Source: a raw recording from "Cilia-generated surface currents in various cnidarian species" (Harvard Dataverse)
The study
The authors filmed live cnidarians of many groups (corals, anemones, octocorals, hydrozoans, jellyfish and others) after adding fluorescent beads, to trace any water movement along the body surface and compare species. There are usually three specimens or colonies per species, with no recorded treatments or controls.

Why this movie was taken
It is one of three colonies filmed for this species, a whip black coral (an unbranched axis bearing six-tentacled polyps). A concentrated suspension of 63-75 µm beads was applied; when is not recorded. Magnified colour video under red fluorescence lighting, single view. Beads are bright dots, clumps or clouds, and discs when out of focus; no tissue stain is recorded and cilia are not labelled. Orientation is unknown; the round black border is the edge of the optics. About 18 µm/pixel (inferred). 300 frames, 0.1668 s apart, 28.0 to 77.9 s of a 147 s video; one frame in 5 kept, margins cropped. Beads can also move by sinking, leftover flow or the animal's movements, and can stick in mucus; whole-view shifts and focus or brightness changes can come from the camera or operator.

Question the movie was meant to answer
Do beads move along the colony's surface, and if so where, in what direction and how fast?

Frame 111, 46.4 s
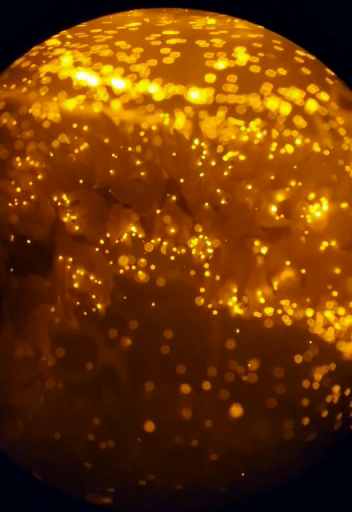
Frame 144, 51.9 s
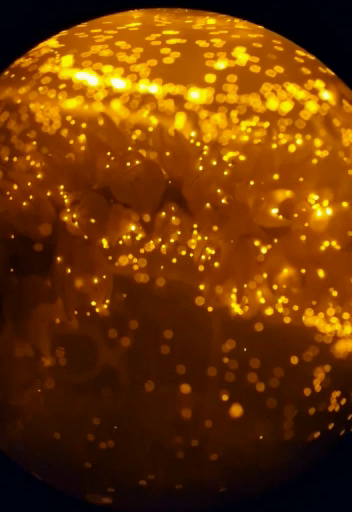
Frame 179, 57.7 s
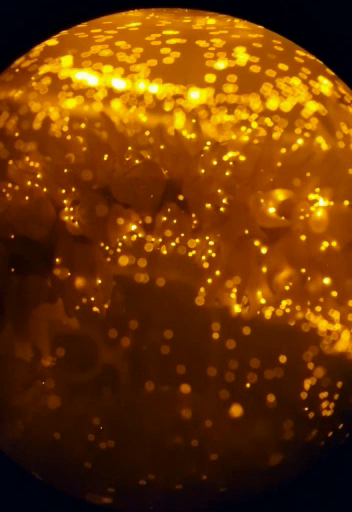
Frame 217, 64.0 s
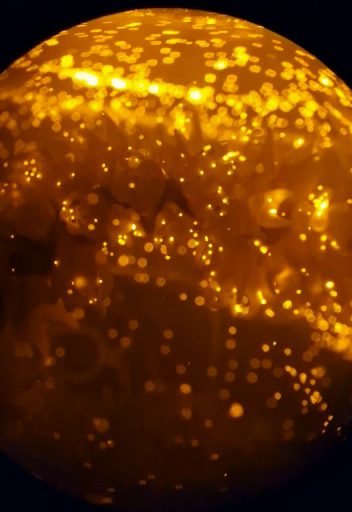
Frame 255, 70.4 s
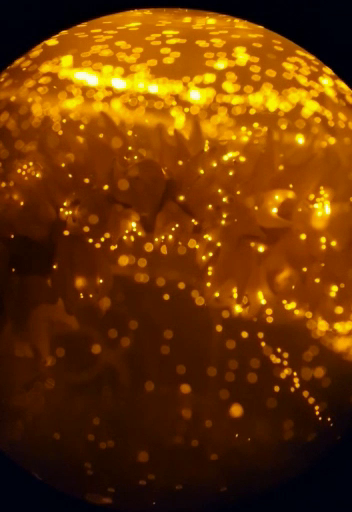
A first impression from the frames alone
One polyp closes a ring of beads into a single clump, loses a few, and keeps a diffuse glow. Seen: from about 44.7 s beads about 0.3 mm apart converge into one bright clump by about 47.8 s. At least two beads then slide out to the polyp's tip and the rest become a soft glow that stays to the end. Beads at the same tip stay sharp, so a general refocus does not explain it. Inference: this may be a mucus-bound bolus partly taken in and partly rejected. It is also the clearest surface-linked, convergent bead motion in the movie, unlike the one-way streams elsewhere. Tentacle or tissue folding over the beads is the main alternative, because no mouth is resolved.

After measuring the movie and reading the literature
Black coral polyp gathers and keeps some beads
On one polyp of a whip black coral, beads closed in on one spot, two slid away and the rest became a lasting soft glow, and one later bead lost its sharp outline at the same spot, which may be beads entering the mouth, although tissue covering them is not excluded and earlier beads passed the same spot without being kept.

What counts against the reading comes first. Before frame 100, seven bead tracks crossed the same spot and none left a glow; the spot's light fell back to 797 units at frame 99. Tissue around the spot also moved while the first clump closed: 0.99 px in six frames, against 0.11-0.30 px later, with a test shift of 1.5 px recovered correctly. My earlier statement that the polyp hardly moves applied only to patches at its edge. Covering by tissue is therefore a live rival.

The observed sequence stands, for one polyp. Three tracked beads closed from an rms radius of about 130 um to 50 um over frames 101-118. They came from one side, so "ring" is too strong. Two beads slid toward the tip, and light worth one or two beads stayed as a diffuse glow. A second event followed: one bead moved into the same spot, lost its sharp core at frame 174, and the glow rose from 4,174 to 7,453 units, about one bead. It then stayed for about 21 s. Tissue moved little at the moment of this second loss (0.33 px) though more just before it (0.63 px).

I infer that beads entered a mouth (about 0.6). Seen are convergence, partial release, loss of sharpness and retained light. Untested are the mouth itself, ciliary or mucus driving, and whether beads are inside the body. Speeds of 94-155 um/s lie within the sinking rate allowed by Methods, so they do not prove ciliary transport. Tests that would decide are a side view, sections, and the last 69 s of the recording; none can be run here.

Could processing have produced it? Each frame shown is a raw single frame, with no averaging or projection. Keeping one frame in five limits the timing of core loss to about 0.2 s and can swap bead identities inside the clump. Red saturation makes bead counts from light approximate. The excerpt ends at 77.9 s, so later ejection is unknown. A single view cannot tell inside from underneath. Drift and general refocus are excluded.

The complete sequence appears in 0 of 2 other movies; gathering alone appears in 1 of 2. A glow on another polyp here disappeared, so retention is not general.

The nearest paper I opened, PMC13319206, already reports black coral ciliary flow toward mouths, occasional ejection, and ingestion of microalgae. What remains is another species, larger inert beads and a bead-by-bead record: a modest example of a known behaviour.

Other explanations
1. Tissue or a tentacle covers the beads (about 0.25). For: around the spot, median apparent tissue motion was 0.99 px per 6 frames at f112-118, against 0.11-0.30 px in the quiet late windows (f220-226, f270-276); a 1.5 px test shift was recovered as 1.51 px. Event 2 also has 0.63 px (90th percentile 1.39) at f162-168. Against: 0.33 px at f168-174, when the core is lost, and 0.19 px just after; the bright tissue line left of the clump stays near x=65 from f104 to f128 and fades rather than sweeping over the beads. Half the area was masked by beads in event 1, and bead glare can mimic motion. Not excluded. 
2. Beads settle into a pocket or stick in mucus below focus (about 0.12). For: allowed sinking is up to about 167 um/s, so the speeds fit sinking. Against: two beads leave the same point and neighbours stay put. 
3. Refocus, drift or camera change (<0.02): excluded by sharp neighbours and static patches. 
4. A passing out-of-focus bead (<0.03): the glow stays about 21 s; such discs cross in seconds.

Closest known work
PMC13319206 (opened in passages), the nearest: in Stichopathes sp. and Antipathella wollastoni, ciliary flow carries particles to mouth openings, particles are occasionally ejected from the mouth, and Stichopathes ingests microalgae. Left as new: another species, 63-75 um inert beads instead of 2-3 um algae, and a bead-by-bead account. 
PMC13111671 (opened): source paper; same species, currents toward mouth parts. 
PMC8795188 (abstract only): a stony coral examines and sheds microplastics. 
Lewis 1978 on black coral feeding is cited in PMC13319206; not read.

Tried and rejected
An automatic sharp-to-glow detector gave 200, 355 and 243 hits, mostly too unspecific to use. A grid search for stable flux steps flagged 3 of 858 points, none diffuse, but its 8 px spacing also missed the known spot, so it says nothing about how rare the step is. Colour did not separate glow (0.66), beads (0.72-0.76) and discs (0.63-0.81). Radial profile: bell-shaped glow against one plateaued disc, weak evidence. A patch shift at f142 (-9.4, 7.9 px) on the upper polyp body is probably beads crossing it, not checked.

